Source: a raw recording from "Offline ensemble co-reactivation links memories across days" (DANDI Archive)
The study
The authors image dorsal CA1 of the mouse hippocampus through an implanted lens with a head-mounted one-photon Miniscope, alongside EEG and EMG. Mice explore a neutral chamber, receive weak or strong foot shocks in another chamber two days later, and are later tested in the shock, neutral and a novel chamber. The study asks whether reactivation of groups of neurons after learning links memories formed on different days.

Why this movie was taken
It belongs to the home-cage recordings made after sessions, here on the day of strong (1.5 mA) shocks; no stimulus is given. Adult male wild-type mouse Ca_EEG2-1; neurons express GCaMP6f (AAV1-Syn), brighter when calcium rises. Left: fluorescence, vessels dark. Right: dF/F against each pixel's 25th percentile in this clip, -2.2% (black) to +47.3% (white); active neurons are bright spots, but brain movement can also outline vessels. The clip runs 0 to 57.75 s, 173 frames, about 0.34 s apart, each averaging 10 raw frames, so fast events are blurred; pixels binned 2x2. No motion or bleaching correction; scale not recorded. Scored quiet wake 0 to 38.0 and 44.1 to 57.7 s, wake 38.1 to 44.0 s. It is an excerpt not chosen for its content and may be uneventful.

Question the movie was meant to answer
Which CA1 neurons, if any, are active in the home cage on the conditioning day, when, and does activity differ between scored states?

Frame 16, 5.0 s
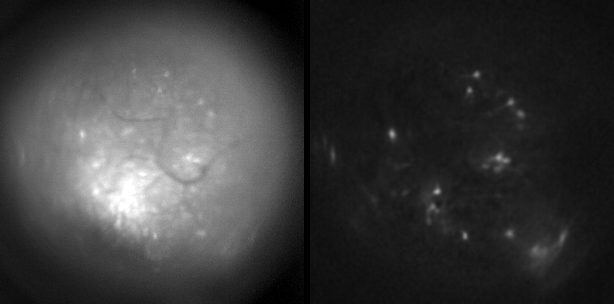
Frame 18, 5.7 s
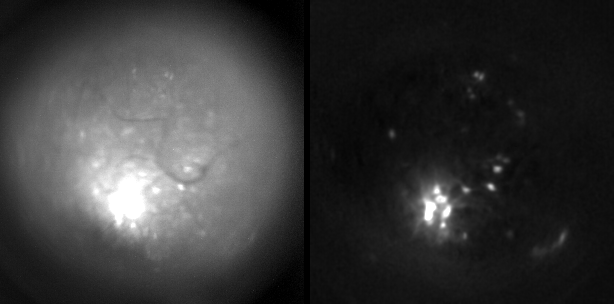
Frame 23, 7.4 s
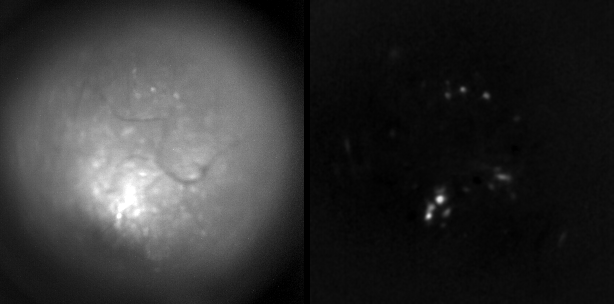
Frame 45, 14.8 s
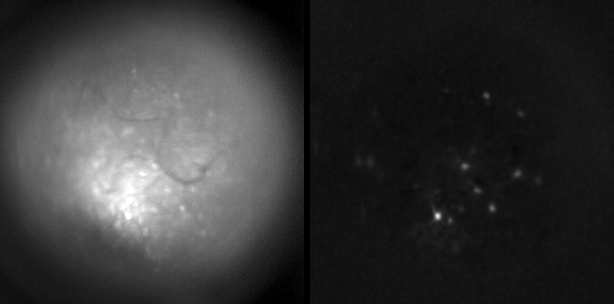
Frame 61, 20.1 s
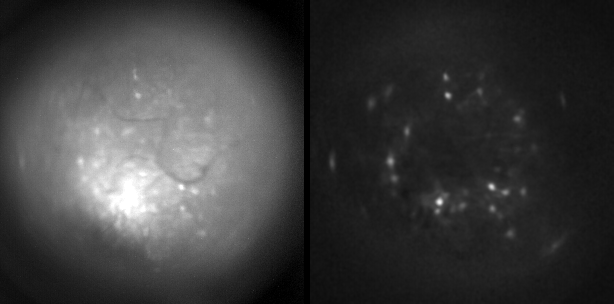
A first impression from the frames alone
What looks like the same four-cell cluster refires after about 13 s. Seen: at 5.0 s and again at 18.1 s, a cluster of about four cells inside the curve appears in nearly the same arrangement and relative positions. Two members already show at 4.7 s, before the rest. Both times, elongated cells at the far rim and some cells beyond the curve are lit, although those outer cells match only partly. At 9.7 s the same general area is active but with a largely different membership. The notes describe constantly shifting groups and did not link these two frames. Inference: this could be a small fixed assembly, reactivated among otherwise changing sets, and it is the kind of unit the study is about. Caution: 18.1 s also shows dark-edged speckle, so a repeated tissue or focus shift could reveal the same resting cells twice.

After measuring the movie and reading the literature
Four neighbouring hippocampal cells light up together twice
In a resting mouse, four neighbouring hippocampal neurons and one further away each lit up within about 1.3 seconds of one another on two occasions 13 seconds apart, but with so many cells active, this one-minute clip cannot tell a recurring group from chance.

What cannot be settled comes first: whether these cells form a lasting group needs the full hour of recording and the EEG, and neither was supplied. All claims concern five cells, two episodes, one clip, one mouse.

The reader saw something real. Inside the vessel curve, four CA1 cells brighten around 5.0 s and the same four around 18.1 s; a fifth, about 58 pixels away, joins both times. They return to the same places within about 0.4 pixel, and estimated image displacement over the clip is 0.4 pixel or less. Onsets are staggered and decay is calcium-like, so a focus shift is unlikely. Averaging did not create the spots, but it and slow decay exaggerate simultaneity: C and E lead and D is last both times, yet the four cells spread over 1.3 s the first time and 0.5 s the second.

Is it a fixed assembly? The field is busy: 149 cells with two or more events give 496 onsets. Searching the whole field, four-cell local repeats as loose as this one appear in 55% of time-shifted shuffles, and matched-lag repeats as good in about 60%. Shared membership is matched in 35-77% of shuffles for the windows I fixed, but in only 12% when windows shift slightly, where this pair is the best in the clip. No search-corrected test falls below 5%, and planted four-cell groups sit at the detection limit, so the negative is weak.

Several measurements point the other way. The five cells taken alone give P = 0.0012, and onset order across nine shared cells correlates at 0.92, but both were chosen after seeing the match. More cell pairs coincide four or more times than in shuffles, 11 against about 1. All four of B's events match E, and neither A nor B ever fires without another member within about 2.3 frames, although one of those companions may be spill-over. A genuine small assembly therefore keeps roughly one chance in three.

In three other clips of the same mouse and field these cells are mostly silent and never fire together, although 21-72 of the 149 sites are active. None is a home-cage clip. Any link to shock or memory is untested.

The source paper reports quiet-wake bursts and co-reactivation of ensembles defined by earlier sessions, not, in the passages read, such a local repeat. The nearest paper opened already shows spatial clusters of spontaneously correlated CA1 cells. What is left as new is a single example.

Conclusion: a true double co-firing of the same cells, more likely than not chance overlap in dense activity, with a small assembly possible.

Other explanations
1. Small genuine assembly, or a repeated trajectory, in quiet wake: about 35%. For: points (a)-(f). Against: two occurrences only, C's lead differs by about 0.8 s, no search-corrected test below 0.05, not seen in 3 testable clips.
2. Motion or focus shift revealing resting cells: about 3%. For: dark-edged speckle at 18.1 s. Against: displacement <=0.4 px, staggered onsets, changing relative amplitudes, decay. The registration had no planted-shift control, and fixed-pattern bias toward zero is possible, though the vessel also looks fixed by eye. The cause of the speckle was not tested.
3. One source plus scatter, or processes of one cell: about 2% for the whole group. Against: distinct centroids, peak times and events. For B-E it is less unlikely: all B events match E and thin streaks join spots in frames 15-16, but E has four events without B.
4. Rising activity after about frame 50 makes circular shifts imperfect. Independent +-2 s jitter gave an equally high null for the matched-lag test (P 0.85-0.90); it was not run for the final local count.

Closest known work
NEAREST, opened: PMC3964823, two-photon CA1; spontaneously correlated cells form spatial clusters, correlation falling with distance. Same kind of local co-activity; differs in head-fixed trace conditioning and in averaging over pairs. Left as new: only one example of a specific group firing twice in a minute in a home cage after shock, not above chance.
PMC11666460 (opened): same dataset; CA1 bursts in quiet wake and ensemble co-bursting over an hour; ensembles defined by earlier sessions.
PMC11501041 (opened): CA1 synchronous calcium events in immobility and assembly detection; interneuron-stimulation focus.
PMC12933062 (opened): no local clustering of place-cell tuning in CA1; bears against reading meaning into the cells' adjacency.
PMC12517686 (abstract only): synchronous CA1 ensembles in novel exploration.
PMC4622933 (Villette et al. 2015, recurring CA1 sequences): tried, not in the open collection, not read. Malvache et al. 2016 (awake assemblies): cited in the source paper, not read. These two titles suggest an even closer precedent.

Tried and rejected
Frame-cosine similarity with a global shuffle: sparse shuffled frames inflate cosines; not used.
P = 0.0012 for the named cells and rho = 0.92: chosen after seeing the match; reported but not accepted as tests.
Local four-repeat at +-2 frames (P 0.19) and the count of seven centre cells in a check (0 of 60 shuffles as high): a check locates the only such hit at frames 1/173, another group joined by wrap-around, so neither bears on A-D.
Surprise-weighted local search: its best hits are other cells and times, none the reported pair.
A stronger candidate repeat elsewhere (onsets near frames 99-104 and 145-151, 9 cells at 46-48 frame lag, searched P 0.04-0.07; five cells) includes adjacent rim sources that may be one cell; not pursued. Matched-lag repeats above the 12-shuffle maximum also occur in movies 600 and 610, and equal it in 596 and 608, so repeat structure beyond this null exists in the dataset; not followed up.
Checks (registration part) and 36 failed on code errors.
AVERAGING AND EXCERPTING: 10-frame averaging (0.34 s) and GCaMP decay make staggered onsets look simultaneous in a still and hide ripple-scale timing; they did not create the spots, which are in the raw panel. The 58 s excerpt limits the evidence to two episodes.

